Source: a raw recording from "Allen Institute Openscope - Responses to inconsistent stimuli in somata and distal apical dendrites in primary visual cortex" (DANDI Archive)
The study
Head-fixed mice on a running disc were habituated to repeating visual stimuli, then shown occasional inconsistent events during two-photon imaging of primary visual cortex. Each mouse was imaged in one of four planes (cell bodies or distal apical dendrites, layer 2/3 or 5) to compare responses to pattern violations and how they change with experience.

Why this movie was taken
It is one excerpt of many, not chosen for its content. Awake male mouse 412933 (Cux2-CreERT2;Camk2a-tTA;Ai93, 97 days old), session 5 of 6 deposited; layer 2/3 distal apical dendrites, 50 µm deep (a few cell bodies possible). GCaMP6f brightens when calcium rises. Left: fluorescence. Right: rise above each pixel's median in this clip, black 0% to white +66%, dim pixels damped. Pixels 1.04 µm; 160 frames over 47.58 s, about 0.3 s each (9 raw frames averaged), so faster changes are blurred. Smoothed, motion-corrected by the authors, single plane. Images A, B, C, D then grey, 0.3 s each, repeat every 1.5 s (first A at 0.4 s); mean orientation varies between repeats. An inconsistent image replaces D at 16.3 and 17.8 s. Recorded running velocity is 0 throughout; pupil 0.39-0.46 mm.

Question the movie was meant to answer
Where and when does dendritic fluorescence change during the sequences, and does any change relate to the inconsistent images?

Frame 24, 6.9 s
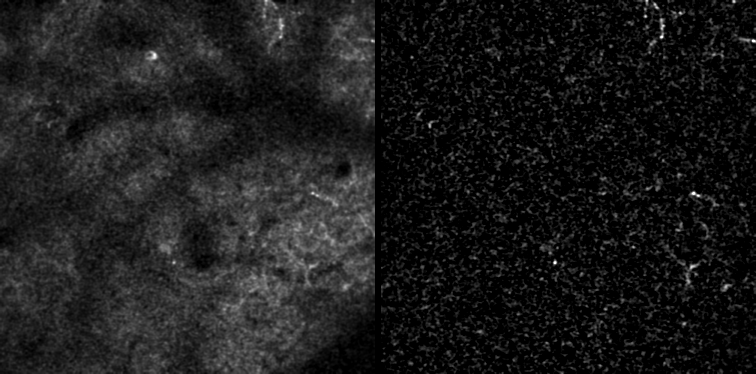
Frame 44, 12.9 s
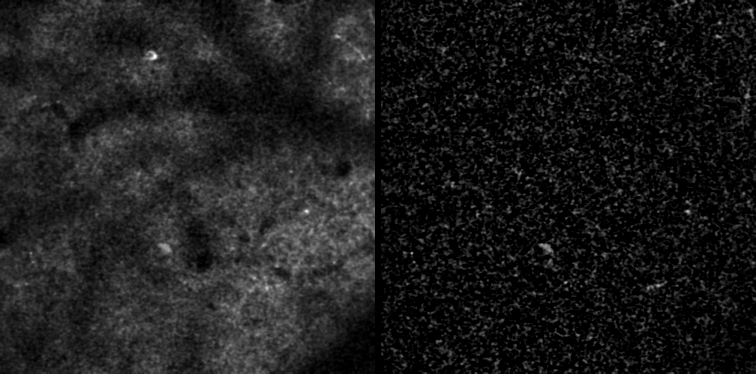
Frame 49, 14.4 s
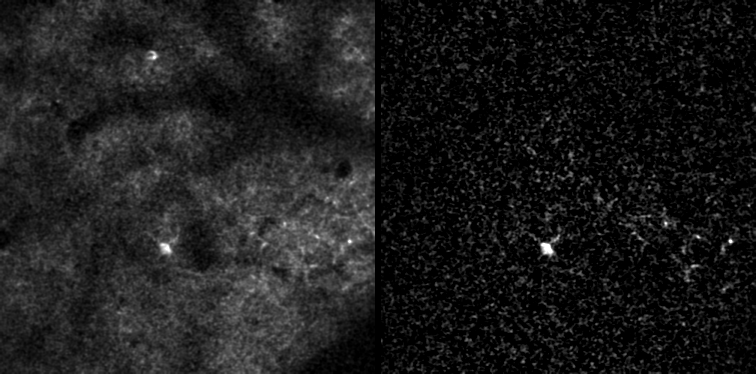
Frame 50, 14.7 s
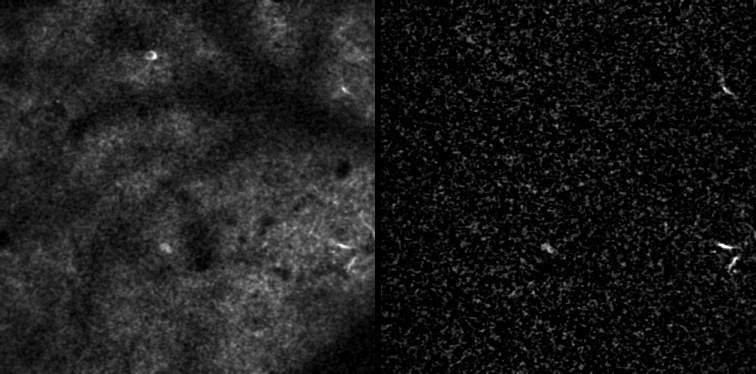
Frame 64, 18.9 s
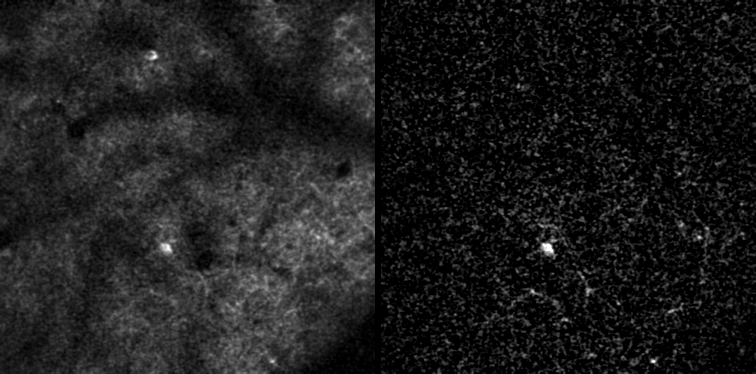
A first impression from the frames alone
A widely separated set (beaded branch, double spot, edge spot) lights together twice, 20 cycles apart, and may be one axon. The sheets at 6.6-6.9 s and 36.5 s show beads, double spot and edge spot at matching positions in both episodes. The notes followed the beads and the double spot separately and did not link them. Both sheet times fall around A. These structures are beads or spots with little shaft between them, and the double spot stays on for one to several seconds, while most branches clear in about half a second. Layer 2/3 neurons also send axons into layer 1, and Cux2 labelling does not exclude them. The set could therefore be the boutons of one labelled axon firing a train, not dendrite. The alternative is spines on several dendrites sharing a presynaptic axon. If it is axonal, part of the 'tuft' signal in this dataset reports output.

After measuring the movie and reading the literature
Scattered dots in cortex brighten together three times
In the surface layer of mouse visual cortex, about a dozen small glowing sites spread over roughly 0.3 mm brightened together once and faded unusually slowly, and five of them clearly did so in all three episodes of a 48-second clip, as if they were parts of one nerve cell, but whether output fibre or input branches cannot be told.

Axon or dendrite cannot be decided: a depth stack, whole-session full-rate traces and finer imaging are needed and were not available. What can be tested is whether the parts light together.

They do. Sites were chosen from the large episode (frames 22-28) only and scored in two others. Of 16, five pass in both frames 17-18 and 121-125: a bead, the double spot, the edge spot and two more near the top edge. None of 77 other active sites does, and in quiet windows 0-2 of the 16 pass. A time-shifted correlation map agrees. Eleven of the 16 do not pass in all three: two belong to another ensemble, and the far isolated spot passes twice. So the firm claim is five sites in three episodes, with a wider, weaker set spanning about 290 µm.

The slow fade is real but belongs mainly to one episode: tau 1.7 s, against one of 170 other events in this clip above 1.37 s. After the third episode it is 0.67 s, which 7 of 170 others exceed. I infer longer firing rather than a slow structure. The double spot fades slower still, also after leakage from a neighbouring branch is removed. Timing around A is not supported beyond three onsets, and nothing happens at the inconsistent images.

One neuron is the likeliest source (about 70%). For axon: beads in line, dispersed dots, and no dominant piece: the largest holds 25% of the set's area, against 42-89% in four seed maps with a visible cell body. Against: the branch has a shaft, ordinary width, and those cells also give far dots of similar size and are sometimes slow. A thin plane through a dendritic tree makes dots. The missing dominant piece may only mean that the cell body is out of plane. I lean to dendrite (50%) over axon (30%).

Artefact: motion or focus shifts would move all structures, whereas the sites act alone at fixed places; the global median was subtracted and 0.005% of pixels are saturated. Nine-frame averaging hides order and can merge repeated events into one slow fade, so the 1.7 s may be summation. The single plane could produce the dotted look from a continuous tree, and the clip median and short excerpt limit the test to three episodes. These could produce the appearance, not the co-activity.

Nearest opened paper: PMC6974354, tuft-wide correlation in layer 5 V1 cells with a warning about axonal contamination. Left as new is one example. The passages read in the source papers treat layer 1 regions as dendrite segments. That tuft signals in this dataset report output is not shown.

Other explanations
1. Dendritic tuft of one layer 2/3 cell cut by the plane (about 50%). For: the targeted structure; tuft-wide co-activity is established in layer 5 V1 cells; maps seeded on visible cell bodies elsewhere also give many small far pieces (median 13-15 px versus 16 here); visible shaft and reference-like width. Against: no cell body or large piece in this set: the largest piece holds 25% of its area versus 42-89% in four seed maps with a visible cell body; slower fade in the large episode than 169 of 170 other events.
2. Axon with boutons (about 30%). For: beads in line, small far dots, dispersed area, prolonged signal; terminals brighter than the flanking axon is known. Against: width and dots do not discriminate; long firing would also light dendrites; slow fades also occur at dendrites of visible cells.
3. Several similarly tuned neurons or a mixture (about 12%). For: 11 of 16 sites not in every episode. Against: 0 of 77 other active sites share the first and third episodes.
4. Spines on several dendrites sharing an axon (about 6%). Against: shaft signal.
5. Artefact (about 2%): see full report.

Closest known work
Nearest: PMC6974354 (opened, passages). Same: separated tuft branches of one V1 neuron are highly correlated (r=0.92), and it warns of contamination from axons or dendrites of other labelled cells. Differs: layer 5, sparse labelling, reconstructed cells. Left as new: only this particular layer 2/3-line example with a prolonged episode.
PMC6664352 (opened, passages): axonal calcium is larger at terminals than in flanking axon. Differs: identified long-range axons.
PMC10192216, PMC10860604 (opened, passages): same dataset; compartment taken as dendrite.
Not opened, abstracts only: PMC8979587 (branch-specific failure of spike-evoked calcium in layer 2/3 dendrites); PMC8918919 and PMC9247711 (labelled long-range axons in V1).

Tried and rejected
- Width as an axon test: no difference.
- Small own area as a mark of slow sites: no difference in 5 of 6 movies (p 0.18-0.94); rec_15962839 p 0.009, uncorrected.
- Dots as an axon signature: cell-body-bearing sets give similar far pieces.
- Slow decay as an axon mark: visible-cell seeds are sometimes slow. Fits above 1.37 s number 2-43 of 172-854 events per other movie; many are ill-conditioned, caused by repeated events, so not used as a rate.
- Nine of the ten slowest of 98 sites are in the set, but several lie on one branch and share the same episode; the double spot is not in that list.
- Leakage into the double spot: removing the neighbour's trace cuts frame 143 from 41 to 14 but leaves all three episodes.
- Phase locking to A: not supported; three onsets, two in A and one in grey by frame centre, other ensembles spread over all phases.
- A second dotted set at 205,36: essentially one episode.
- Whole-set membership of all 14-16 sites: narrowed to 5.

